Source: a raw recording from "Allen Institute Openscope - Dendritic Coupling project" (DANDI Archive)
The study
Awake head-fixed mice, free to run on a wheel, watch Gabor-patch sequences and natural movies whose patterns are violated in later sessions. The project asks whether coupling between apical dendrites and cell bodies of pyramidal neurons depends on how well visual input matches predictions.

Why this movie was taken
It is one recording of many, not chosen for what it shows, from a session without violations. Male mouse 635489 (Cux2-CreERT2;Camk2a-tTA;Ai93), 146 days old, posteromedial visual area. Layer 2/3 pyramidal neurons express GCaMP6f, which brightens as calcium rises with activity. Two planes were recorded simultaneously by two-photon at 9.5 Hz: left, nominal 40 µm, aimed at apical dendrites (may include upper somata); right, nominal 176 µm, aimed at cell bodies. A bright cell can ghost at the same spot in the other panel. Blank screen 0 to 9.8 s; then Gabor sequences to 50.2 s (four 0.3 s images, 0.3 s blank, every 1.5 s). Mean running speed was 1 to 4 cm/s until about 12.5 s, then 0, apart from 1 cm/s at 45 to 47.5 s. The 160 frames each average three raw frames (about 0.31 s), so single images are barely resolved. Motion-corrected and denoised by the authors; contrast fixed separately per panel, gamma 0.7. Scale not recorded; view may be rotated or mirrored.

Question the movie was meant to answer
How does calcium signal in each plane behave over time, and does it vary with the visual stimulus, running or the signal in the other plane?

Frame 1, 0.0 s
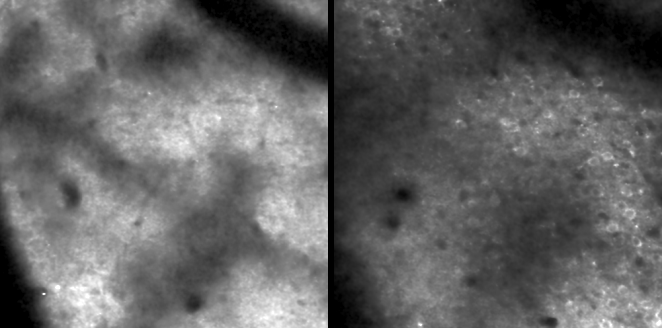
Layer 2/3 pyramidal neurons of a higher visual area are being filmed at two depths. Their cell bodies lie in the deeper plane, where many appear as rings because GCaMP6f fills the cytoplasm and is largely kept out of the nucleus. Their apical dendrites rise toward the pia and branch into tufts. In the shallow plane these thin branches, mixed with labelled axons, merge into a fine-grained neuropil in which I cannot trace single dendrites. Blood vessels carry no indicator and absorb light, so they probably account for the dark bands and round holes, including shadows cast onto the deeper plane.

From other work, basal and perisomatic inputs carry much of the feedforward visual drive, while tufts receive much of the feedback from other cortical areas and higher-order thalamus. Spikes, and regenerative events in dendrites, let calcium in and brighten GCaMP. The experiment asks whether tuft and soma signals become more or less coupled when visual input violates prediction; this session, without violations, provides a reference.

The mouse is now walking slowly before a blank screen, so any activity is not driven by patterned images. Some somata are brighter than their neighbours, but one frame cannot separate recent firing from high resting calcium or strong expression.

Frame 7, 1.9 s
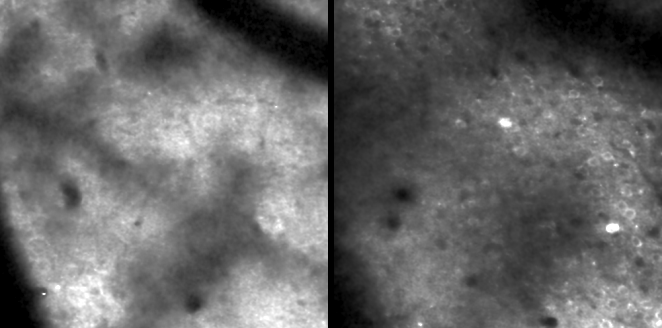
Two layer 2/3 pyramidal neurons have probably just fired bursts, without any patterned image to drive them. The upper cell had a weaker calcium rise first, peaking near 0.6 s and fading by 1.3 s, then rose again and became far brighter by 1.9 s. The second, farther down among the ring-shaped somata, stayed at baseline until 1.3 s, brightened as a ring at 1.6 s and climbed further. GCaMP6f rises within about a tenth of a second, so calcium still climbing across two frames suggests several spikes rather than one. The second cell's nucleus now looks filled, probably through display saturation and light from cytoplasm above and below.

Neighbouring somata barely changed, so strong firing is sparse rather than a population-wide response to walking. Two overlapping events cannot show shared input. The diffuse neuropil signal, however, rises by about 2 per cent in both planes together between 1.3 and 1.9 s, so many weakly active neurites may be joining in, although slight brain movement could also brighten both planes. No single tuft branch stands out; a small shallow spot over the second cell copies its position and timing and is probably a ghost.

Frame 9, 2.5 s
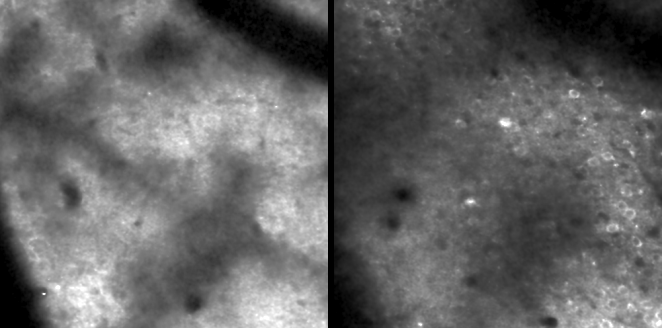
Activity is passing from one sparse set of layer 2/3 neurons to another, still on a blank screen. The lower of the two earlier cells has probably stopped firing: its calcium signal fell sharply by 2.2 s, then more slowly, as calcium was presumably pumped out or into stores and GCaMP6f released it. Its dark nucleus has reappeared, supporting saturation and scattered cytoplasmic light as the cause of the filled look. The upper cell fades more slowly, perhaps because it fired more spikes or is still firing.

Meanwhile, a compact, soma-like source left of the dark central zone and a cell near the right edge brightened at 2.2 s and remain bright, while a ring-shaped soma near the upper vessel rose only by 2.5 s. These staggered onsets argue against one synchronous drive, though slow walking or internal state could still bias firing.

The shallow plane is not silent. A thin, curved process near its dark margin brightens for the single frame at 2.5 s, with no comparably active cell beneath it, so a short stretch of dendrite or axon has probably taken up calcium. The diffuse neuropil signal meanwhile eases in both planes. None of the somatic events has a tuft branch that can be traced to it.

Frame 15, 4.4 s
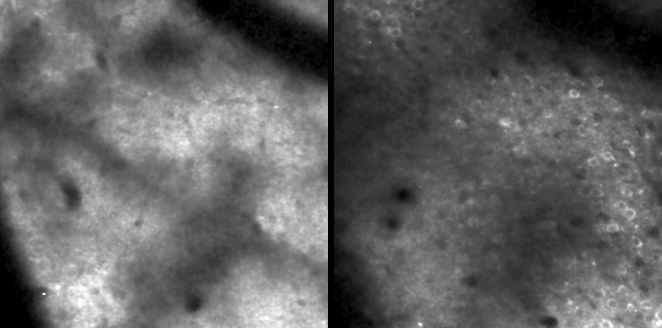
The ring-shaped soma near the upper vessel now has one of the strongest calcium events so far, again without patterned images. Its signal climbed from 2.5 s to saturation at 3.2 s, stayed high at 3.5 s, then fell quickly to a ring by 3.8 s and keeps only about a fifth of its rise at 4.4 s. The extended climb fits a burst or train of spikes, and the fall fits calcium clearance after firing stopped; saturation hides the true peak. A smaller cell in the lower right group is also raised from 3.2 to 3.8 s.

The cells active earlier had mostly faded by 3.2 s, so the upper cell probably was not still firing strongly. By 4.4 s few somata stand out, so activity remains sparse and sequential, although the mouse is still walking slowly.

In the shallow plane a ring-shaped, soma-like spot brightens at the matching position, clearest at 3.2 s. Its location, shape and timing make a ghost likelier than a tuft event, so it is not evidence of dendrite–soma coupling. Apart from it, the diffuse neuropil signal has a second, smaller peak at 3.2 s and then sinks in both planes together, so part of the neuropil may follow the same shifts in network activity as the somata.

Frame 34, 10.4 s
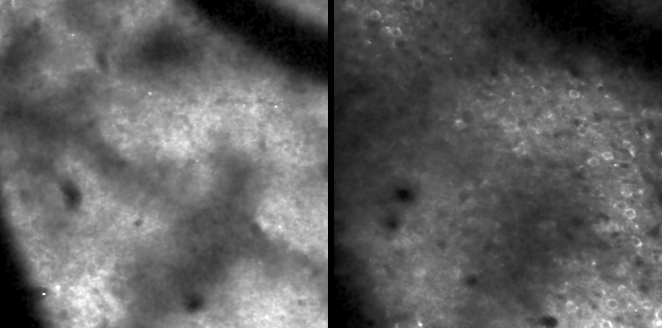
Sparse firing continues, then the deeper plane quietens before the first Gabor patches appear, with no obvious population response to their onset. At 5.0 to 5.4 s two layer 2/3 neurons are strongly active. One ring-shaped soma, part of a touching pair, has its cytoplasm lit intensely, yet is close to baseline by 6.0 s, as expected if a brief burst ended and calcium was cleared. Its partner stays steady, so close neighbours need not fire together. The other is the upper cell that fired around 2 s. It peaks at 5.0 s, drops by 6.0 s, brightens again to saturation at 6.6 s and fades by about 8 s, so its long elevation comes from at least two bursts rather than slow clearance. At 7.9 s a third soma, in the sparse region beyond the paired vessels, brightens briefly.

From about 8.5 to 10.4 s no soma stands out, although the mouse is still walking, so walking alone does not sustain strong firing here. Only about 0.6 s of Gabors has passed, so weak or selective responses could be missed. The diffuse neuropil signal rises slightly in both planes at 6.3 s and sinks to a low at 8.8 s during the walk, so it does not simply follow running either. Slow changes in its fine puncta are probably produced by denoising across neighbouring frames.

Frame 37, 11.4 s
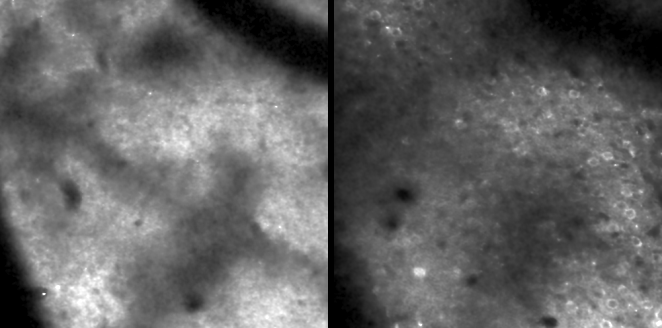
Sparse firing has resumed in layer 2/3 as the first Gabor sequence ends and the second begins, with different neurons active at different moments. Beside a small dark vessel profile, one soma-like source brightens by 10.7 s, stays raised at 11.0 s and has mostly faded by 11.4 s, as expected from a brief burst followed by calcium clearance. A neighbour to its left, which already fired on the blank screen at 7.9 s, stays only faintly visible until 11.0 s, then brightens abruptly at 11.4 s, so it probably fired several spikes within about one frame. A ring-shaped soma in the dense upper cluster also brightens at 11.4 s, while a fainter cell above the paired vessels peaks near 11.0 s.

The scattered onsets could reflect selectivity for different Gabor images, but similar sparse events occurred on the blank screen and walking continues. Repeated responses at the same point in later sequences would be needed to show visual drive. The diffuse neuropil signal rises by about 1.5 per cent in both planes between 10.7 and 11.4 s, as these cells fire, which may reflect a shared rise in network activity. No single tuft branch can be matched to a soma, and a faint shallow spot over the abrupt cell is probably its ghost.

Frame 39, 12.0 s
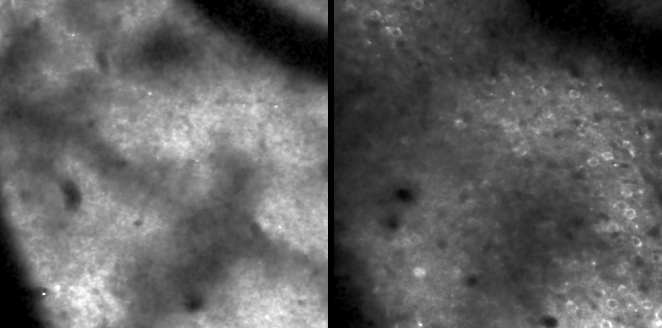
The latest cluster of layer 2/3 bursts is fading while the second Gabor sequence is still being shown. The soma that lit abruptly at 11.4 s gained more calcium at 11.7 s, then lost much of it by 12.0 s, so its spiking probably lasted only a few tenths of a second before clearance took over. It still looks filled when dimmer and no longer saturated, so the optical section may graze cytoplasm above or below its nucleus.

The ring-shaped soma in the upper cluster was still bright at 11.7 s but now resembles its neighbours, and a bright soma in the upper left corner has faded too.

These cells were bright around the second sequence's start, yet no soma stood out just after the first began, and the abrupt soma had already fired at 7.9 s without any image. That weakens, but does not exclude, a reliable response to the opening image, since two sequences are too few. The diffuse neuropil signal falls back in both planes by 12.0 s as the bursts subside. A faint shallow spot over the brightest soma, strongest at 11.7 s, is probably a ghost.

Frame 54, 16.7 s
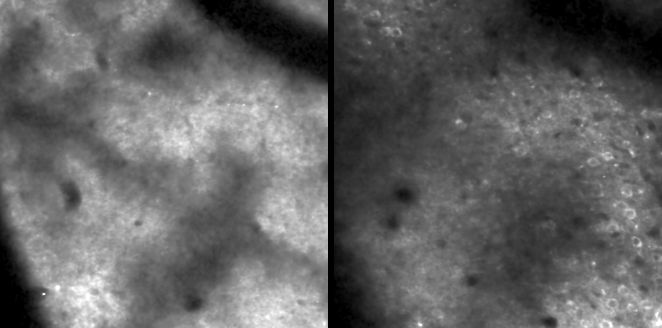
The soma that lit at 11.4 s fires another burst before falling silent. Its calcium climbs again by 12.6 s, near the end of the second Gabor sequence, while a small source toward the dark edge brightens briefly. The soma is faint by 13.6 s and merges into its surroundings by about 15.8 s, as expected from clearance without another large burst.

Firing does not stop when the mouse stops at about 12.5 s. The ring-shaped soma in the upper cluster that was bright at 11.4 s fires again at 13.3 s, and the upper cell that burst repeatedly on the blank screen brightens at 14.2 s and fades soon after. Only from about 15 s do the somata go quiet. A similar lull came during walking, so one stop cannot establish that lower arousal caused this one.

Three more sequences have begun since 12.6 s. The upper-cluster soma was bright soon after two onsets, at 11.4 and 13.3 s, but not after the next two, and the soma of 11.4 s shows no comparable rise. A reliable response to each sequence therefore looks unlikely, although weak responses, adaptation or image-specific responses remain possible. The diffuse neuropil signal changes little, and no tuft branch matches these bursts.

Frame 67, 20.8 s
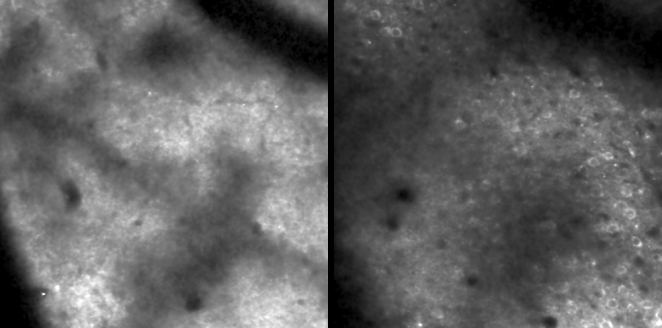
Strong, sparse firing returns to layer 2/3 although the mouse has stood still since about 12.5 s, so running is not required for it. A soma near the lower edge goes from inconspicuous at 18.0 s to intensely bright at 18.9 s and is still bright at 19.6 s, probably after a burst or repeated spiking. By 20.2 s only a faint trace remains, as expected once firing stops and calcium is cleared.

The ring-shaped soma near the upper vessel, which fired at 3.2 s, then brightens at 20.2 s and is nearly back to baseline by 20.8 s, probably after fewer spikes. The first event appears near a sequence's start and the second near its end, so they share no obvious response to sequence onset, although preferences for different images remain possible.

The diffuse neuropil signal stays raised by nearly 2 per cent in both planes from 17.0 s to about 20 s, then falls by 20.8 s. It therefore brackets the two bursts without needing running, and may report a broader active period. A shallow spot at 19.2 s matches the lower-edge soma's position and timing, so it is probably a ghost rather than tuft activity.

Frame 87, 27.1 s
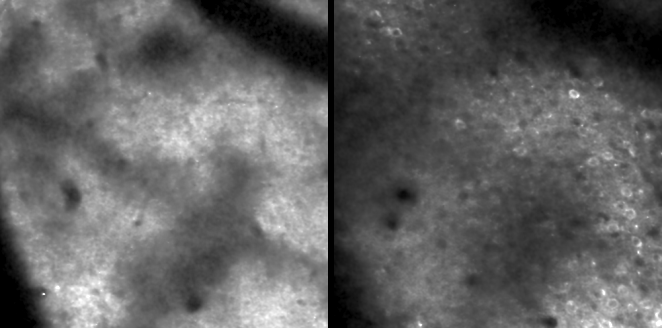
One layer 2/3 pyramidal neuron in the upper cluster, near the large vessel, has fired strongly while the mouse stays still. It is the ring-shaped soma that burst at 3.2 s and weakly at 20.2 s. Its cytoplasm is a modest ring through 24.9 s, is brightly lit by 26.2 s, climbs to saturation at 26.8 s and has already lost more than half of its visible rise at 27.1 s. A climb spread over about 0.6 s probably reflects repeated spiking, as in its event at 3.2 s, and the quick drop suggests that firing is ending.

The climb begins as one Gabor sequence ends and peaks early in the next. Near the same early point of a previous sequence, at about 23.8 s, the cell was at baseline, which argues against a fixed response to the pattern. Before this, the source beside the small vessel, active at 11.0 s, fires again at 22.4 s, and a soma at the lower edge is bright at 23.0 to 23.3 s but not at 24.0 s.

Most other somata change little, so activity stays sparse without running. The diffuse neuropil signal rises slightly in both planes at 26.2 s, as the neuron fires. No tuft branch can be matched to it, although calcium confined to a few fine branches could go undetected.

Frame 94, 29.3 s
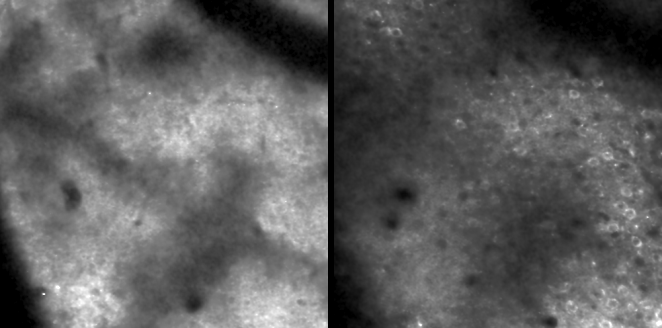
The upper-cluster neuron has probably stopped its burst, and calcium clearance is now returning its cytoplasm to baseline. Its steepest loss came between 26.8 and 27.1 s; the ring is dimmer again at 27.4 s, then fades more slowly to near its neighbours' level by 29.3 s. That rapid early fall supports my view that repeated spiking, rather than slow clearance, kept calcium high before 27.1 s.

As it fades, the shallow plane shows a local event of its own. A short streak near the lower right margin brightens abruptly at 27.4 s and is largely gone within two or three frames, with nothing active at the matching deep position. A ghost is therefore unlikely; a dendritic branch, or less likely an axon, has probably taken up calcium, from a back-propagating spike or a local one.

Two smaller deep sources, one beside a ring-shaped soma near the right edge and one in the lower cluster, also dim by about 28.4 s. They are much smaller than neighbouring somata, so they may be labelled processes or the edges of cells cut by the optical section.

Nearly a whole Gabor sequence runs from 27.8 s without another strong rise, so the upper neuron does not respond reliably to each repeat. The mouse remains still, and the diffuse neuropil signal sinks in both planes toward 29.3 s.

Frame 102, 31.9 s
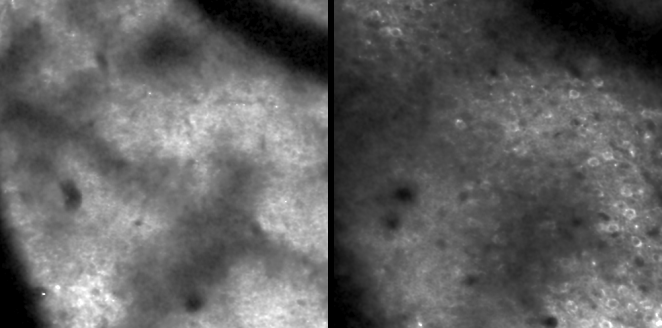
Several layer 2/3 neurons fire in closer succession than usual, then fall quiet while the mouse stays still. A ring-shaped soma near the lower edge is bright at 30.3 s and near baseline by 30.6 s, probably after a very brief burst. By then calcium has begun rising in three separated cells: one beside the large upper vessel, one at the inner side of the upper cluster, and one in the lower right group. The first two peak at 30.9 s, while the third is already dimming. All are close to baseline by 31.6 s, as expected from short bursts followed by clearance.

The shared rise falls around the blank between Gabor sequences, so the later sequence's onset, at about 30.8 s, probably did not start it. A response to the last image or its offset, common input, or chance could explain it. The same cells were not raised at the equivalent point near 29.3 s, so the response is not reliable.

The diffuse neuropil signal drops to its lowest so far at 29.7 s and recovers in both planes by 30.6 s, as the cells fire, which slightly favours common input. A small shallow spot over the lower right cell at 30.6 s is probably a ghost.

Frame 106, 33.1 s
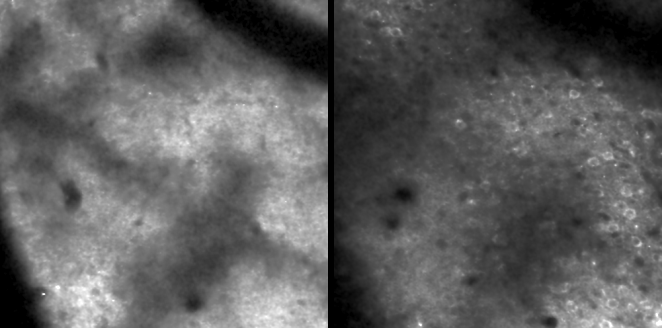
Layer 2/3 stays quiet through this interval, with no strong burst while the mouse stands still. The ring-shaped somata keep nearly constant brightness, which probably reflects resting calcium and expression level rather than firing. A faint, small source at the inner edge of the cell-rich region may be brightening at 33.1 s, but one weak frame is not enough to call it a burst.

The lull is informative because it includes the blank near 32.1 s and the start of the next Gabor sequence at about 32.3 s. The three cells that rose together around the previous blank stay near baseline, which further weakens a reliable response to the last image or its offset and leaves chance, transient shared input or a variable response as likelier explanations.

The diffuse neuropil signal falls by a little over 1 per cent in both planes between 32.2 and 33.1 s, so the background activity probably sags with the somata. With no distinct event in either plane, the interval cannot test coupling within a neuron.

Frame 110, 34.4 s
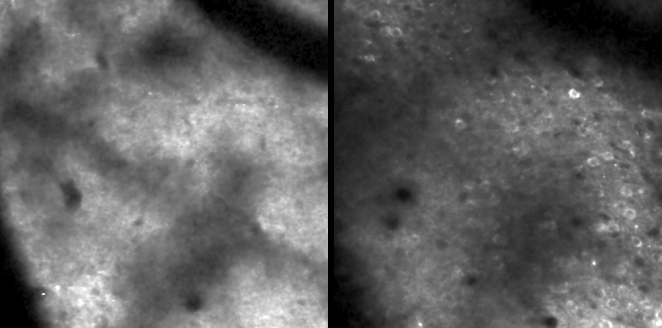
Strong, sparse firing returns to layer 2/3 after the lull, while the mouse stays still. The ring-shaped neuron near the upper vessel, the one that burst at 3.2, 20.2 and 26.8 s, stays at baseline through 33.8 s, brightens at 34.1 s and is near saturation by 34.4 s. Its steep, continuing climb suggests several spikes in a few tenths of a second, with calcium entry still outpacing clearance.

Smaller rises accompany it: a compact source in the lower right group that peaks at 34.1 s, and, at 34.4 s, a soma in the upper left group and a cell beside a ring-shaped neighbour that barely changes. Such spread could reflect shared input or chance.

A Gabor sequence began at about 33.8 s, so visual drive is possible, but the upper neuron was quiet at the equivalent point near 32.9 s, so any drive is not reliable. The faint inner-edge source has apparently faded. The diffuse neuropil signal climbs in both planes from its low at 33.1 s as the cells fire, which fits a shared rise in network activity, but no tuft branch can be matched to a soma. A faint shallow spot over the upper neuron is probably a ghost.

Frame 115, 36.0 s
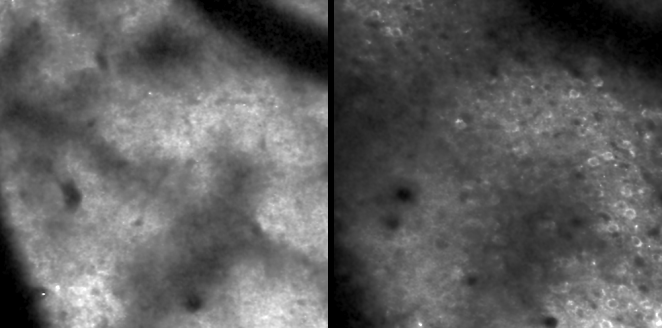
Layer 2/3 activity passes from one neuron to the next and then subsides, with the mouse still. The upper neuron had essentially peaked at 34.4 s, so firing now falls behind clearance: its ring is dimmer by 34.7 s, still raised at 35.3 s and near its usual level by 36.0 s. This decline is more gradual than after its 26.8 s burst, perhaps because a few more spikes slowed it.

One member of a touching pair brightens at 34.7 s and is mostly back to baseline by 35.0 s, while its partner barely changes, as expected from a brief, cell-specific burst. A soma in the upper left group also peaks at 34.7 s. A cell near the right-hand group then rises at 35.0 s, peaks at 35.3 s and fades by 36.0 s. It began around the blank, before the next Gabor sequence at about 35.3 s, so that onset probably did not trigger it; a late-image response or spontaneous firing could.

The staggered peaks argue against one synchronous input. Yet the diffuse neuropil signal peaks in both planes at 35.0 s and falls by 2 to 3 per cent by 36.0 s, so the bursts sit within a slower, shared rise and fall. Movement of the brain could contribute, and no single tuft branch stands out.

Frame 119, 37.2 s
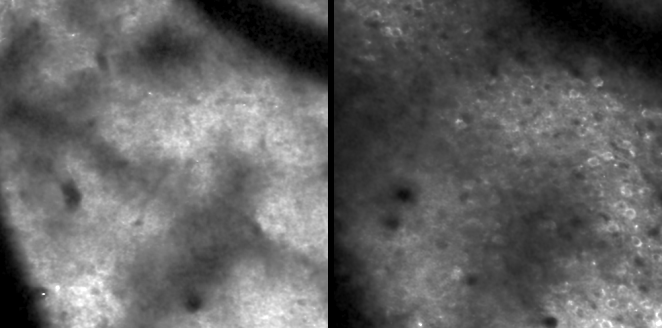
Layer 2/3 settles into another lull while the mouse stands still, with no neuron starting a strong burst. The upper neuron's ring loses a little more brightness as residual calcium is probably cleared, and a small source at the inner edge of the cell-rich region fades from 36.0 s to near its surroundings by 37.2 s. Most other somata stay near their usual level.

The lull spans the end of one Gabor sequence, the blank and the start of the next at about 36.8 s. The cell that rose around the previous blank, near 35.0 s, does not repeat at the equivalent point near 36.5 s, and the upper neuron stays low near 37.1 s, so neither responds reliably to each repeat. Spontaneous or variable responses now look likelier for both.

The diffuse neuropil signal is low in both planes near 36 s and climbs again by 37.2 s, before any strong somatic burst. Widespread weak activity in dendrites and axons could cause this, but so could slight brain movement. No local tuft event appears, and without a strong somatic event there is no single-cell coupling to test.

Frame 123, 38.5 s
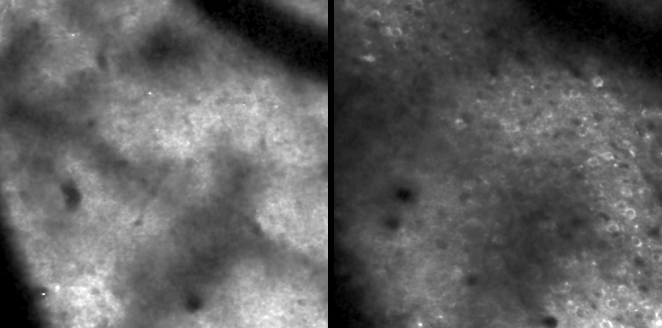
Layer 2/3 leaves its lull with a few staggered calcium events while the mouse stands still. The soma near the lower edge brightens by 37.5 s, is stronger at 37.9 s and has lost about half of its rise by 38.2 s, probably after a short burst followed by clearance. A neighbour above it, at the position of the soma that fired at 11.4 s, rises more weakly at 37.5 s and is almost back to baseline one frame later, fitting fewer spikes. An elongated source in the upper left group then brightens by 37.9 s and is still visible at 38.5 s; it could be an obliquely cut soma or a process.

The ring-shaped soma beside the large upper vessel, which rose at 30.9 s, also brightens moderately from 37.5 s and stays raised through 38.5 s, probably from repeated weaker firing. The more active ring next to it, which burst at 34.4 s, stays at baseline, so the two neighbours fire independently here. This rise comes in the middle and end of a sequence, whereas the one at 30.9 s began around a blank, which weakens a fixed preference for one image.

The diffuse neuropil signal peaks in both planes at 37.5 s, just as these cells begin to fire, and falls by 38.5 s. A faint shallow spot over the lower-edge soma is probably a ghost.

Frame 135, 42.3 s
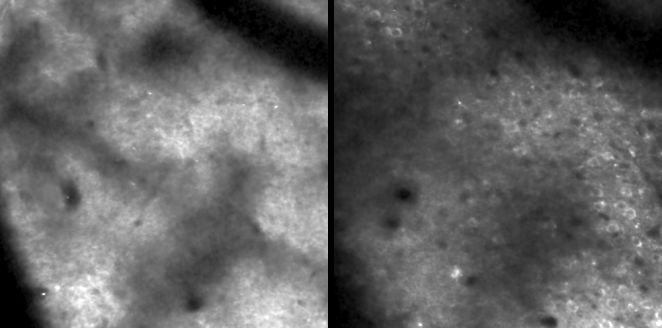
Layer 2/3 falls quiet again before a new strong burst, while the mouse stands still. The elongated source in the upper left group stays bright at 39.1 s but has largely faded by 39.8 s. The ring beside the large upper vessel holds its rise until 38.8 s and is close to its usual level from about 39.4 s, so its renewed firing was probably weak and lasted little more than a second. The upper cell that was so active on the blank screen shows two small rises, near 39.8 s and 40.7 s; otherwise somata change little through 41.7 s.

By 42.3 s the soma-like source beside the small dark vessel profile, active earlier at 11.0 and 22.4 s, is intensely bright, probably after several spikes within a few tenths of a second. Fainter small sources also brighten at the inner edge of the cell-rich region and in the right-hand group. These rises come late in a Gabor sequence, yet all three are low at 41.0 s, near the same point in the previous one. A reliable response therefore looks unlikely; variable drive, shared input or chance remain possible.

The diffuse neuropil signal rises by more than 1 per cent in both planes between 41.0 and 42.3 s, in step with this cluster, which favours some shared input. No tuft branch can be assigned to any of the three sources.

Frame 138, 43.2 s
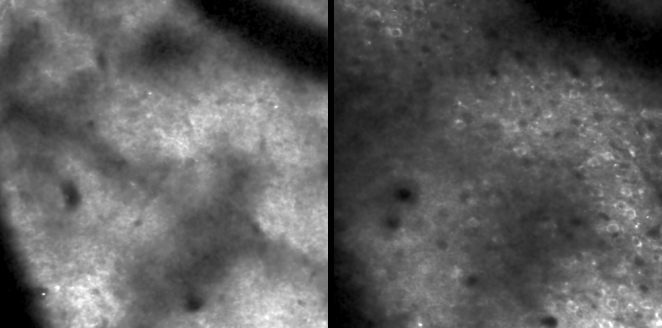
The layer 2/3 neurons that became active near 42.3 s are mostly falling silent while the mouse stands still. The soma beside the small vessel is already dimmer at 42.6 s, still raised at 42.9 s and close to its surroundings by 43.2 s, as expected if a short burst ended and clearance took over without much further firing.

The small source at the inner edge of the cell-rich region peaks later, at 42.6 s, then drops sharply by 42.9 s. That staggered peak argues against one brief synchronous input. Its small size and thin extension suggest a neurite or the edge of a cell. The small source in the right-hand group peaked at 42.3 s and is almost back to baseline by 42.9 s; the bright ring close to it keeps the same level throughout, so it shows resting signal rather than firing.

The declines begin before or around the blank near 42.5 s, and the sequence starting at about 42.8 s brings no clear new rise by 43.2 s, though a delayed response could still follow. The diffuse neuropil signal falls in both planes as these cells go quiet, and no shallow element shows a local event to match the inner-edge source's peak.

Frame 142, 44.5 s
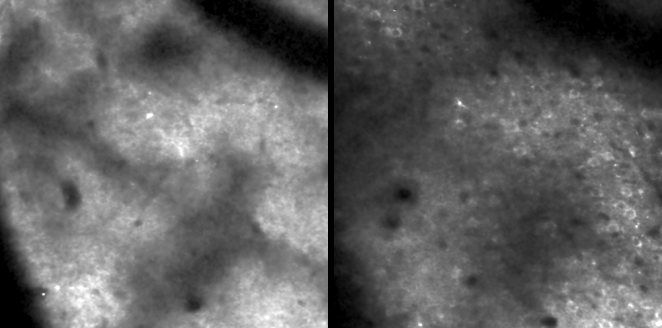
The tuft-level plane now shows its strongest local calcium event, while most of layer 2/3 stays quiet. At 44.5 s a compact element becomes intensely bright, and thin branches running away from it in two opposite directions brighten in the same frame, over roughly six or seven soma widths. The alignment suggests one branching dendrite, or a high-lying soma with its dendrites. No bright cell lies at the matching deep position, so a ghost is unlikely. Several branches rising together fit back-propagating spikes or a widespread dendritic spike better than calcium confined to one branch. The element's faint signal just before may be denoising that spreads a strong event over neighbouring frames.

In the same frame the small deep source with a thin extension, at the inner edge of the cell-rich region, brightens abruptly again. It is displaced sideways from the shallow element by two or three soma widths, so an oblique apical dendrite could link them. But when this source fired at 42.6 s the shallow branches showed no comparable rise, so any link is not one-to-one, and this coincidence could be chance. In layer 5 cells of primary visual cortex, almost every tuft event also appeared at the soma, while many somatic events failed to reach the tuft (PMC6974354); whether that holds here is unknown.

Both rises follow the sequence onset at about 44.3 s, yet neither appeared after the 42.8 s onset, so any visual drive is unreliable. Both also precede the slow running reported from 45 s.

